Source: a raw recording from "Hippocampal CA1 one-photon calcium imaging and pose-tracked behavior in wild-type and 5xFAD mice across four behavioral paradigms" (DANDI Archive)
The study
A collection of 201 miniscope sessions from 47 mice in open fields and a contextual fear task, some after saline or the NMDA-receptor blocker MK-801, made for asking how CA1 cells represent place, movement, objects and context across days, genotypes and treatments.

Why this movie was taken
It is one of many routine sessions, not chosen for its content. Wild-type female F41, 12 months old, freely explores a round 98 cm arena on day 3 of 3, one day after MK-801 (0.3 mg/kg); no injection today. Dorsal CA1 is imaged through a GRIN lens; virally expressed GCaMP6s brightens as calcium rises. Left: fluorescence. Right: local rise above each pixel's 30th percentile, black 0 to white +40.2%, diffuse background removed, so field-wide changes show only on the left. Pixels 2.53 µm. The 59.43 s clip starts 489 s into the session; 178 frames, each averaging 10 (about 0.34 s), so fast changes are blurred. Motion-corrected by the authors; lossy compression leaves blocky texture. Behaviour was scored from a separate video: always by the wall, mean speed 1-8 cm/s, rearing bouts between 0 and 33.3 s.

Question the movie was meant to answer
Which CA1 cells change their calcium signal during exploration, when and where in the field, and does this relate to movement or rearing?

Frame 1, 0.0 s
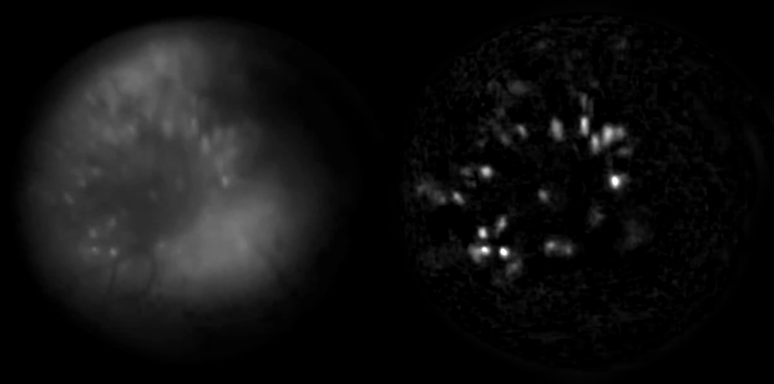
The tissue is dorsal CA1 of a freely exploring mouse, where pyramidal neurons packed in a thin layer receive CA3 and entorhinal input. When such a cell fires a burst, calcium enters through voltage-gated channels (and NMDA receptors at active synapses) and binds GCaMP6s. The sensor brightens within a few hundred milliseconds and fades over a second or more, so each bright soma reports recent spiking rather than single spikes. In other CA1 recordings, only a minority of cells are active at any one place, which makes sparse, shifting groups the expected code. The test here is whether the active group changes with movement or rearing along the wall, one day after NMDA-receptor block; most MK-801 should have cleared by then.

At the start the network is already active but sparse: around twenty soma-sized sources stand above their own baselines, strongest in a lower-left cluster and in one compact cell on the right flank of the dim centre. An upper arc of cells is moderately raised; their elongated outlines may reflect obliquely viewed somata or lens aberration. The broad glow at lower right is probably out-of-focus neuropil and deeper cells. Dark looping lines near the lower edge are probably blood vessels. One frame cannot separate rising from decaying calcium.

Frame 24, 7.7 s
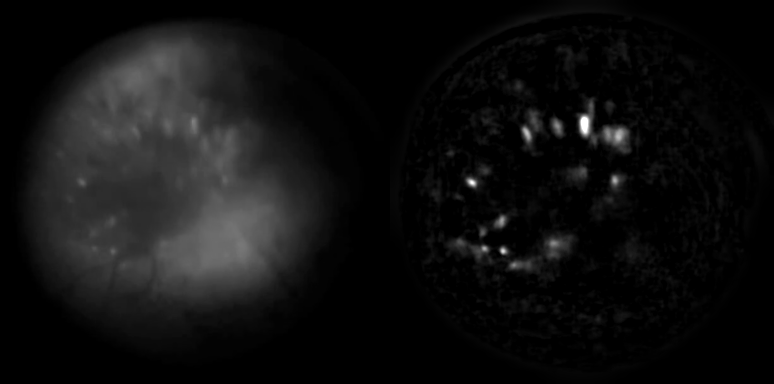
CA1 activity is passing from one small set of cells to another, with each cell on its own timetable. The right-flank cell and most of the lower-left cluster, bright at the start, fade over the whole interval, so those somata were probably already past their main burst. One cluster member instead rises by about 1 s and then declines. Along the upper arc, one soma peaks near 1.0 s and a pair to its right between about 1 and 2.7 s. The dominant arc soma fires at least twice: it reaches the top of the display range by 2.0-2.7 s, dips by 4.7 s and climbs again from about 5 s, as a cell further left in the arc joins in. A compact cell on the left flank shows a modest rise near 1 s, then brightens sharply between 7.1 and 7.7 s.

Fast rises with declines lasting several seconds fit bursts followed by slow calcium clearance and GCaMP6s unbinding, prolonged by renewed spiking in the arc soma. Neighbours moving in opposite directions argue against a shared focus or motion artefact. The mouse covers only about 12 cm in this time, and rearing is scored for most of the first 6.3 s, so a run of place fields along the wall is an unlikely explanation for all of this turnover. Rearing posture, head direction or internally generated firing could contribute, but the left-flank cell's sharp rise comes after the last of these bouts.

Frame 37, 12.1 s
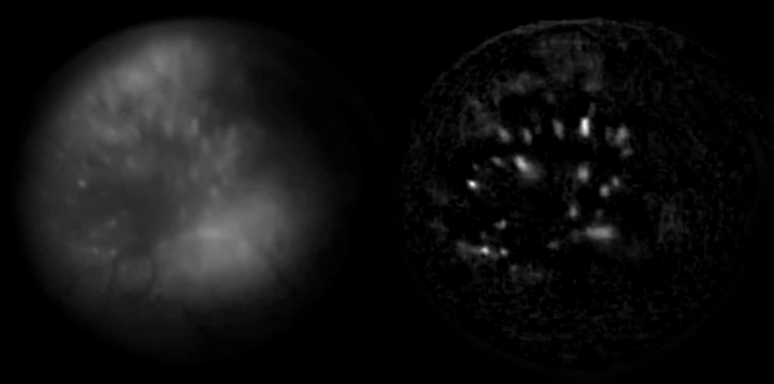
CA1 first continues its staggered handover, then several new sources appear together in the last second. The dominant upper-arc cell and the left-flank cell stay raised while dimming slowly, so calcium is probably still clearing or being topped up by further spikes. The arc cell just left of the dominant one strengthens at 8.7-10.1 s, then fades. One lower-left member rebrightens abruptly at 9.7 s as others fade, and a neighbour beside the fading right-flank cell rises from about 10.7 s. That fits separate inputs to individual neurons.

Between 11.4 and 12.1 s, broad sources brighten along the upper-left margin of the dim centre and at the upper edge of the lower-right glow, with smaller ones between them. Diffuse upper tissue brightens in the raw fluorescence at the same time, so a coordinated burst with neuropil is possible. Contrast at the vessel loops changes by only a few percent, so a focus shift is a weaker explanation, though not excluded. The onsets come as a rearing bout (10.7-11.5 s) ends and the mouse speeds up from 2 to about 4-5 cm/s, so a change of posture, movement or view could have driven them; one coincidence cannot decide.

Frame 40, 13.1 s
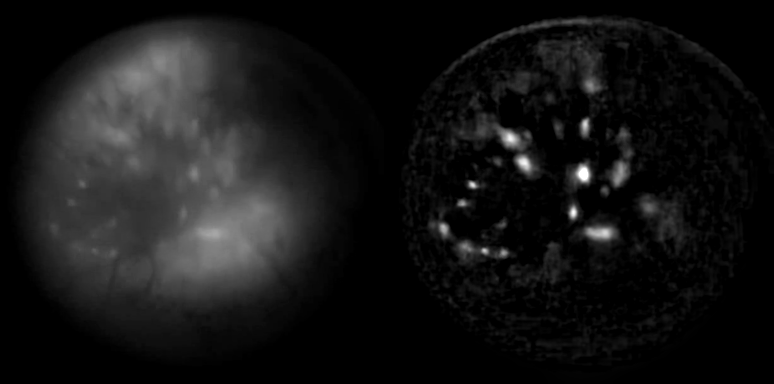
CA1 is recruiting a larger group of cells within about a second, and their staggered timing makes separate calcium transients the better reading of the earlier ambiguous burst. The broad source on the upper-left margin of the dim centre peaks around 12.4-12.8 s and then eases. The source at the upper edge of the lower-right glow and two cells on the right side of the dim centre keep strengthening, one of them becoming the brightest in the field. New cells join on the left flank and far left from 12.4 s, and others at the left end of the upper arc and on the right by 12.8-13.1 s.

Meanwhile the formerly dominant arc cell and the first left-flank cell keep dimming. The raw fluorescence also rises by about a tenth across the whole field, between cells as well as in them. That diffuse part could be neuropil calcium rising with the population, or an optical or blood-volume change; it would not produce the different onsets and opposite trends of the compact cells. Shared excitatory drive probably recruits these cells. No rearing is scored here, while the mouse moves at about 5 cm/s, so locomotion or a new location is the more likely correlate than rearing.

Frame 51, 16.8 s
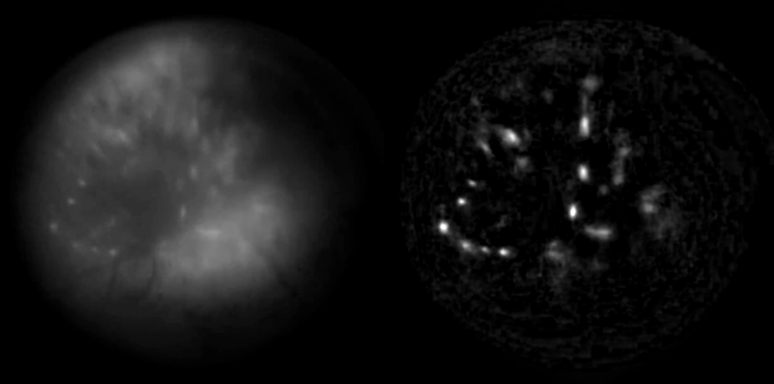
CA1 finishes its shared recruitment by about 14-15 s and then declines slowly, cell by cell. A lower-left cluster member and cells on the left flank still rise to 14.1-14.8 s. The broad source on the upper-left margin of the dim centre stays bright until about 15 s and then fades, while its lower neighbour falls sooner. The brightest cell right of centre and the elongated source at the upper edge of the lower-right glow also dim over about three seconds. This persistence and gradual decay support real GCaMP6s transients in the recruited group. The field-wide glow stays raised while the mouse is at its fastest (8 cm/s at 14-16 s) and then eases, which could be neuropil calcium following movement but also an optical change.

Other neurons run against the decline. The compact cell just below the bright one strengthens by 14.4 s and holds, and the far-left cell becomes brighter by 15.4 s, probably through further spiking. At 16.8 s the formerly dominant upper-arc cell, still dimming until then, abruptly fires again, with a thin extension above it that may be a dendrite or an overlapping neighbour. This rise falls inside a short rearing bout (16.1-17.0 s), as one of its earlier rises did, but two coincidences do not establish a rearing response.

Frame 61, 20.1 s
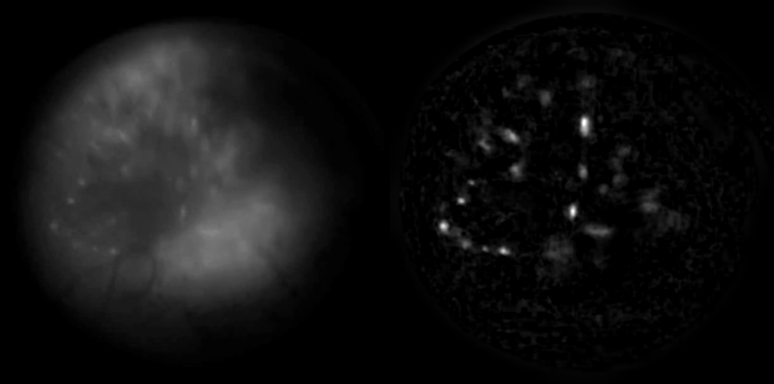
CA1 stays in a decay phase, with calcium falling in most of the recruited cells and little new firing to replace them. The upper-arc cell that refired at 16.8 s peaks around 17.1-17.5 s, then dims only slowly. Its thin extension and the diffuse cap beyond it fade sooner and are weak by 20.1 s. If they are a dendrite, its high surface-to-volume ratio could speed calcium clearance, but a weak signal or an overlapping cell would look similar.

The bright cell below it, on the right of the dim centre, fades steadily, while the next one down loses brightness more slowly. The far-left cell and the lower-left cluster also weaken, and the right-hand patches dim. Different decay rates probably reflect different amounts of continued spiking and buffering.

Against this trend, a small upper cell rises modestly from 17.8 s, and a soma below the arc becomes compact and brighter at 20.1 s, perhaps starting a new transient. The quiet phase comes as the mouse slows from 8 to 2-3 cm/s, which fits reduced shared drive, but the short rearing bout at 19.0-19.6 s brings no general recruitment.

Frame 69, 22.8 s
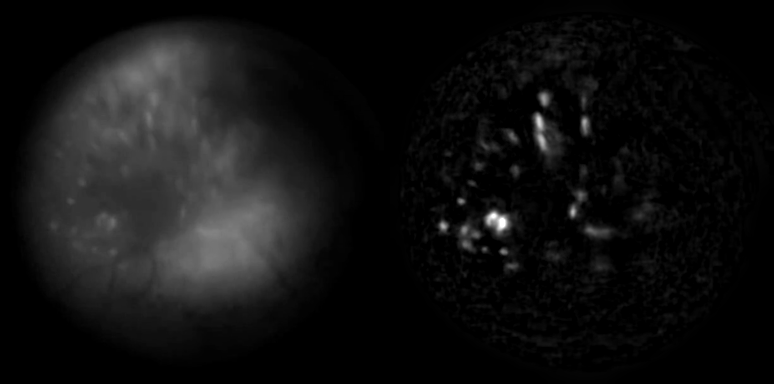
CA1 leaves its quiet decay phase and recruits a new local group, starting around 21.5 s. A faint source inside the lower-left cluster, beside the dim centre, brightens within about a second and resolves by 22.5 s into two lobes about 27 µm apart, now the strongest signal in the field. Two neighbouring somata firing nearly together best explain it: the right lobe sits on the cluster cell that was active alone at 1-7 s, when the left lobe was nearly silent. Almost in parallel, the small upper cell strengthens, two elongated sources below it rise inside a diffuse halo, perhaps neuropil or deeper cells, and a cell on the right of the dim centre joins just above the fading one.

The far-left cell and that older right-hand cell keep fading, so drive is again selective. Weaker lower-left sources appear by 22.5 s.

The upper-arc cell's extension returns at 20.8-21.5 s without a matching somatic rise, favouring an overlapping cell over a passively following dendrite. The soma below the arc fades, so its 20.1 s brightening was brief.

The mouse is nearly still (2 cm/s), and the group's onset falls between two rearing bouts, just before the second starts at 21.8 s. Rearing or preparation for it could have recruited these cells.

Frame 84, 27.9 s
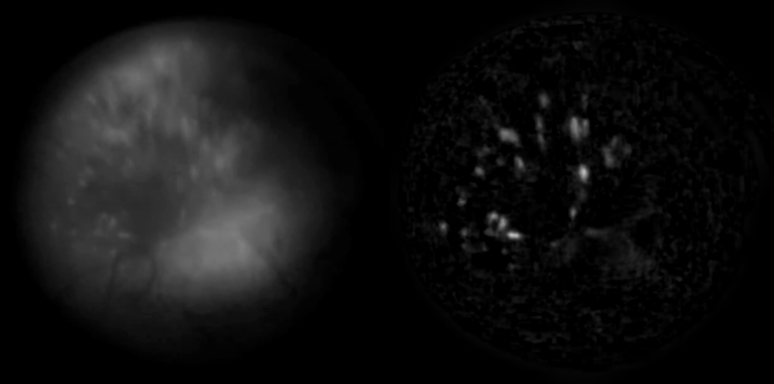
CA1 hands activity from the group recruited near 21.5 s to a new set of cells, with decay and recruitment overlapping. The two-lobed lower-left source dims steadily after 23.5 s, both lobes together. The elongated pair below the small upper cell also fades over several seconds, but its halo is largely gone by 24.5 s, perhaps because weaker neuropil or deeper-cell calcium cleared sooner. The cell just above the older right-of-centre one makes a separate burst, peaking at 23.8 s.

New onsets are staggered: the upper-arc cell's extension and a compact source beside the two-lobed pair by 25.2 s, a cell to the right of the dim centre by 25.9 s, then a stronger one on its upper-right margin and two upper-left cells at 26.5-26.9 s. These last three lie at or within about 10 µm of sites recruited together at 12-13 s, so a partly overlapping set may be active again. By 27.9 s a neighbour flares beside the fading upper-arc cell. All this follows the end of a rearing bout at 23.9 s, so rearing is not its immediate cause; speed rises to about 5 cm/s from 26 s, so movement or location is more plausible.

The lower-right glow also swells by about a tenth between 24.5 and 26.9 s in the raw fluorescence, without a matching rise in the upper tissue, so weak local calcium is at least as likely as motion or refocusing.

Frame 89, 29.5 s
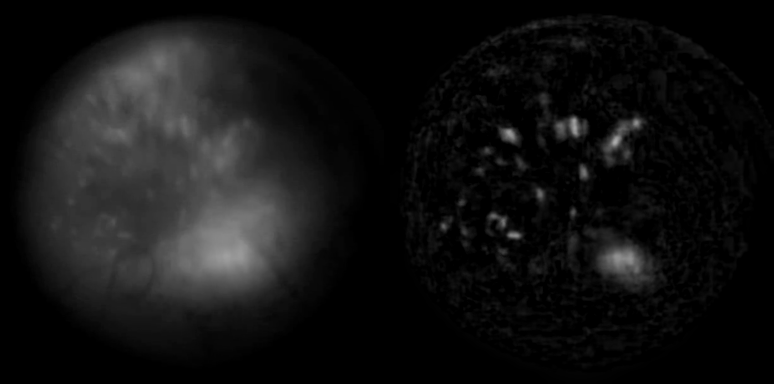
CA1 now recruits a large, blurred source within the lower-right glow, alongside smaller groups elsewhere. The blurred source emerges at 28.5 s and climbs steadily through 29.5 s, brightening in the raw fluorescence too. At about 115 µm across at half height it is several times wider than an in-focus soma, so it probably reports out-of-focus cells or synchronously active neuropil. The vessel loops and nearby somata stay steady, which argues against refocusing as the main cause.

A cell inside the dim centre rises more briefly, from a diffuse patch at 28.5 s to a compact peak near 28.9-29.2 s, then dims. A left neighbour joins the active upper-right pair by 28.9 s. In the right-hand patch, a small outer source leads and an elongated one strengthens by 29.5 s, consistent with staggered firing of neighbours. The upper-right margin cell and the lower-left sources fade, so drive remains selective. The mouse is moving at about 5 cm/s and no rearing is scored, so rearing is not a direct trigger of these onsets; movement or location remains possible.

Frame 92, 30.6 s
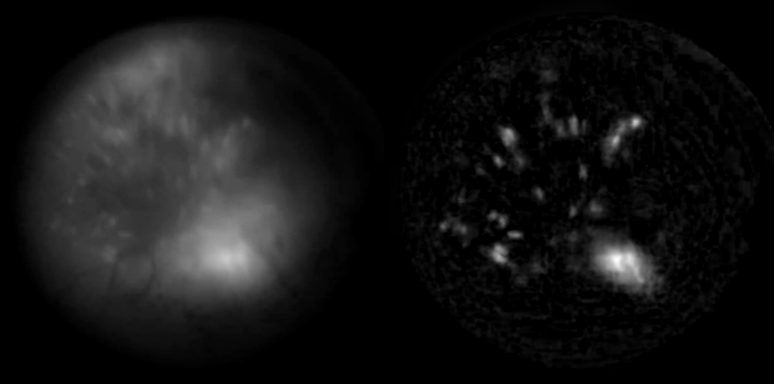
CA1 keeps driving the large lower-right source while recruiting a few separate cells elsewhere. The blurred source climbs through 30.6 s, becoming the strongest signal in the field, and also brightens in the raw fluorescence. Its rise now spans about two seconds, longer than one burst would normally give with GCaMP6s, so sustained spiking or successive recruitment of overlapping cells and neuropil is likely. Finer streaks emerge inside it; these could be processes, or vessel shadows dividing the glow.

Below the lower-left cluster, a paired source appears at 29.9 s and is strong by 30.2 s, probably two adjoining somata firing nearly together. A weaker, diffuse source rises right of the dim centre from 30.2 s, and a small cell beneath the bright upper-left soma strengthens too. Meanwhile the upper-right trio and the upper-right margin cell fade, and the right-hand patch retains calcium mainly in its outer cell and elongated source. These opposite trends favour selective drive over a field-wide artefact, though its behavioural trigger remains unknown.

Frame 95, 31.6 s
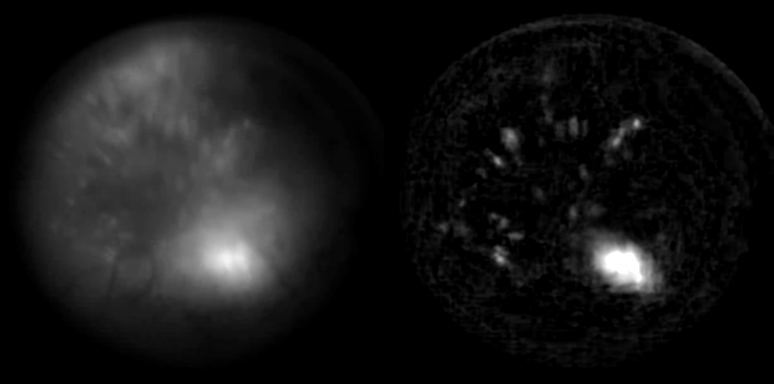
CA1 concentrates its calcium rise in the large lower-right source while almost every other active cell declines. That source climbs through every step, saturating the display at its core by 31.2 s, and the raw fluorescence brightens with it. Its rise has now lasted about three seconds and its bright core has widened, although growing intensity alone would widen a blurred source. The vessel loops hold still, so refocusing is unlikely to be the main cause. Clipping now hides most of the inner streaks, so individual processes cannot be followed.

Sustained firing in overlapping deeper cells and neuropil remains possible. Slow local calcium waves have also been reported in CA1 after viral GCaMP expression, so this may not be ordinary place coding; a travelling front would support that, but none is clear yet.

Meanwhile the upper-left soma, the upper-right pair and the lower-left sources dim gradually, consistent with calcium clearance. A small cell below the upper-left soma strengthens briefly at 30.9-31.2 s, then eases.

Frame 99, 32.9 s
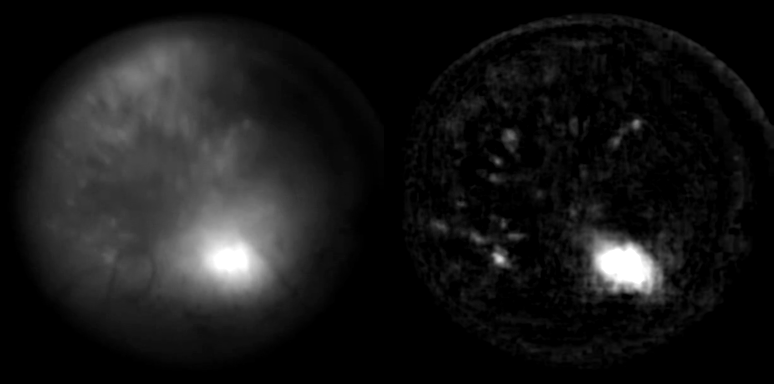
CA1 keeps raising calcium in the large lower-right source, now more than four seconds after its onset. The raw fluorescence still brightens through 32.9 s, so calcium has not visibly begun to fall, although clipping of the core could hide a plateau. The saturated area spreads mainly before 32.2 s, then more slowly, and no part clears behind an advancing edge. That fits sustained, overlapping activity in deeper cells and neuropil, with light scatter enlarging the glow. A slow local calcium wave remains possible, but there is still no travelling front to support it.

Elsewhere, the upper-left soma and upper-right pair keep dimming, consistent with clearance after earlier bursts. A few neurons now run against this: a lower-left source climbs from 32.2 s, the lower member of the nearby pair strengthens at 32.6-32.9 s, and a small cell beneath the upper-left group appears at 32.9 s, while the far-left site barely changes. These modest rises suggest that selective drive continues outside the large event. They accompany a second short rearing bout (32.4-33.3 s) and faster movement, either of which could have contributed.

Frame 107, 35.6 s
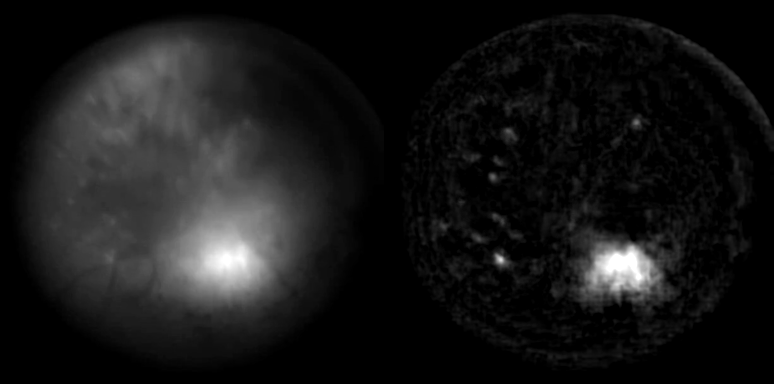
The large lower-right CA1 source finally passes its peak, but its calcium signal redistributes as it falls. The clipped core is widest at 33.2-33.6 s, about five seconds after onset, then shrinks from 33.9 s in both the raw fluorescence and the local rise. It breaks into ragged streaks as the lower-right edge recedes, while the glow on its lower-left flank strengthens and the raw glow broadens. A five-second rise followed by an offset decline makes a slow, spreading calcium event more plausible than before. No sharp front is visible, however, and later firing in deeper neighbours or slight refocusing (the vessel loops change by 35.6 s) could look similar. The event began well outside any scored rearing, so rearing did not start it, although its last rise overlapped a bout ending at 33.3 s.

Elsewhere, the lower member of the lower-left pair becomes compact and strong, then dims slowly, while nearby sources and the upper-left soma fade. A small cell below that soma sharpens by 35.3-35.6 s. Scored rearing had ended by 33.3 s, so it cannot directly explain this later brightening.

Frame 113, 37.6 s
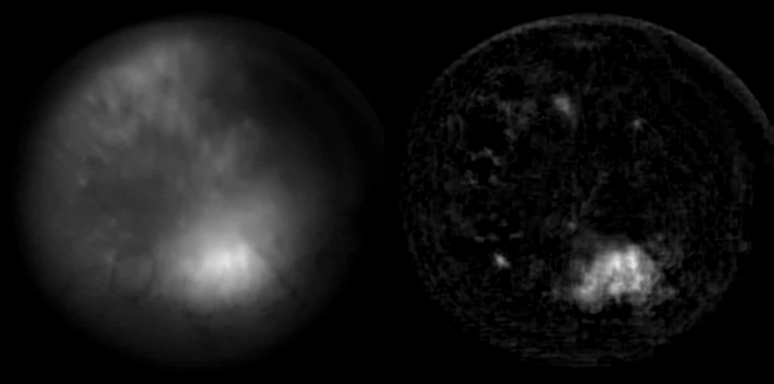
CA1's large lower-right event is now clearly relocating as it decays: calcium falls in the original core while tissue on its lower-left flank gains signal. The clipped core shrinks through 36.3 s and is almost gone by 36.9 s. Meanwhile the lower-left flank brightens step by step, leaving an uneven arch by 37.6 s, and the raw glow flattens and broadens the same way. This directional shift over about two seconds strengthens the case for a slowly spreading calcium event, since simple clearance would dim the whole source in place. Sequential firing of deeper neighbours remains possible. The vessel edges also change, so slight refocusing may sharpen the streaks, some of which could be vessel shadows.

Elsewhere, an upper-arc source emerges at 36.9 s and strengthens by 37.3 s, probably a new burst in one or two somata. The upper-left soma and the small cell below it fade into the background, and the lower-left pair's bright member dims slowly, so ordinary selective firing continues alongside the spreading event.

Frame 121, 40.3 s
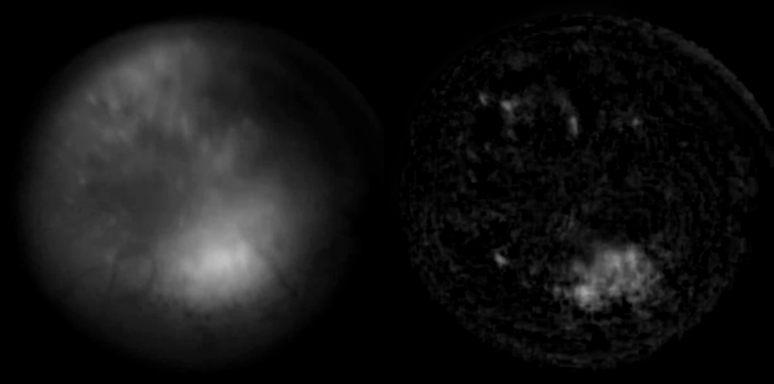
The large lower-right CA1 event keeps losing calcium, but unevenly, nearly 12 s after its onset. The original core and the top of the arch dim steadily in both the raw fluorescence and the local rise, while the far lower-left end strengthens to 39.0-39.3 s and then eases slightly, becoming the brightest part by 40.3 s. That end, about 110 µm from the core, peaks some six seconds after it, and points between peak in order, so the peak travels at roughly 20 µm/s. In other CA1 work, aberrant calcium microwaves after viral indicator expression move at 5-25 µm/s and span 200-300 µm (PMC11265795); this glow is about 185 µm wide, blurred by scatter. The glow barely advances beyond that flank, so the spread seems to have stalled. This fits a slow, locally confined calcium event well, but also a few deeper cells firing in turn.

In the upper arc, the earlier source fades as an elongated neighbour just below it rises from 37.9 s, peaks near 38.6-38.9 s and decays, probably a separate cell's burst. Two upper-left somata brighten by 40.3 s, although raw detail there sharpens too, so refocusing may contribute. The lower-left pair's bright member slowly fades.

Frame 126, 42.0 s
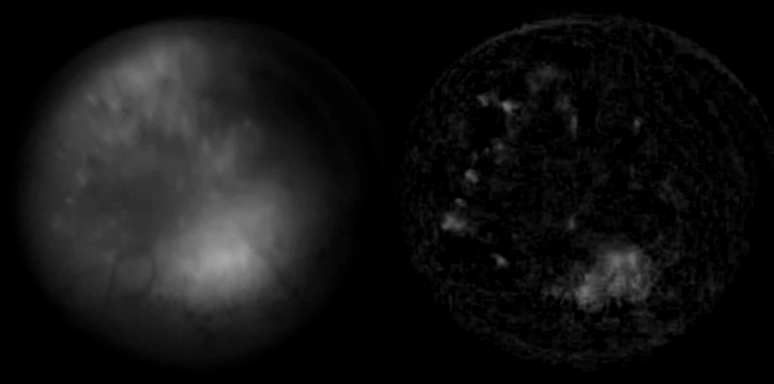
CA1 shifts from the fading large event to recruiting a new group along its left flank, starting near 41.0 s. A far-left source appears there first as a diffuse rise and strengthens through 42.0 s; its centre lies about 15 µm nearer the dim centre than the cell active there at 13-20 s, so it may be a neighbour. The left-flank cell and a smaller source between the two become compact by 41.6 s, and one upper-left soma rebrightens at 42.0 s. Onsets within about a second suggest shared excitatory drive. The mouse moves at only 2-3 cm/s and scored rearing has ended, so neither a run nor rearing accounts for it directly; a head turn, a new view or internally generated activity is possible. The vessel loops change little, so refocusing is a minor concern.

In the lower-right event, the lower-left end now dims too, losing its brief lead, while the raw glow weakens. With no further advance, this supports a spread that stalled and is now being cleared. The upper arc's elongated cell keeps decaying. A faint streaked source just above the event, bordered by a dark line, could be a weak cell or a shifted vessel edge.

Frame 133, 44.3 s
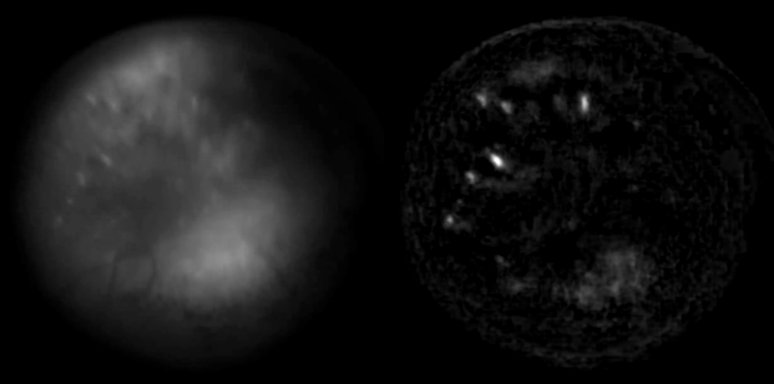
CA1 adds two strong, separately timed bursts to the left-flank activity while the earlier group starts to clear. Between 43.0 and 43.6 s, an elongated upper-arc cell and a compact soma just above the left-flank cell both brighten, and both stand out in the raw fluorescence. The arc cell is already near its peak at 43.6-44.0 s and then eases slightly, whereas the soma climbs through 44.3 s, probably through continued spiking. Near-simultaneous onsets in separated cells suggest shared drive, but their later courses point to different firing durations. The arc cell lies where the thin extension was seen at 17-25 s and now fires without the soma below it, so that extension was probably this separate cell rather than a dendrite.

A faint band beside the left-flank cell appears with them, perhaps neuropil or processes. The left-flank cell dims. The far-left source loses its diffuse part and leaves a compact core about 20 µm from the far-left cell of 13-20 s, so it is probably a different neuron, although a slight refocus may contribute.

The large lower-right event dims across its whole remaining area without advancing, which supports clearance after a stalled spread. The faint streaked source above it largely fades, so its identity stays unresolved.

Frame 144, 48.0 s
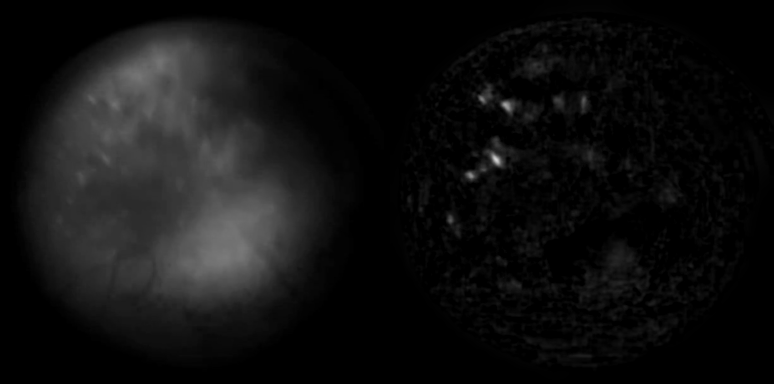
CA1 settles into clearance with little new recruitment: the bursts of 43-44 s decay at different rates. The upper-arc cell loses much of its brightness by 45.7 s and then fades slowly, while the strong soma above the left-flank cell stays near its peak until about 45.0 s and is still the brightest source at 48.0 s. Continued spiking probably prolongs the soma's calcium, although its clipped peak hides the earliest decline.

The arc cell's left neighbour rises modestly by 45.7 s and holds, and a weak source appears between the strong soma and the left-flank cell, which recovers slightly by 48.0 s. The two upper-left somata stay raised while the far-left cell fades, so drive remains selective. Faint patches on the right may be out-of-focus cells.

The lower-right event, now over 19 s old, shrinks to a weak rounded remnant as its lower-left flank clears and the raw glow dims. With no renewed advance, late activity on that flank was probably transient rather than a continuing spread.

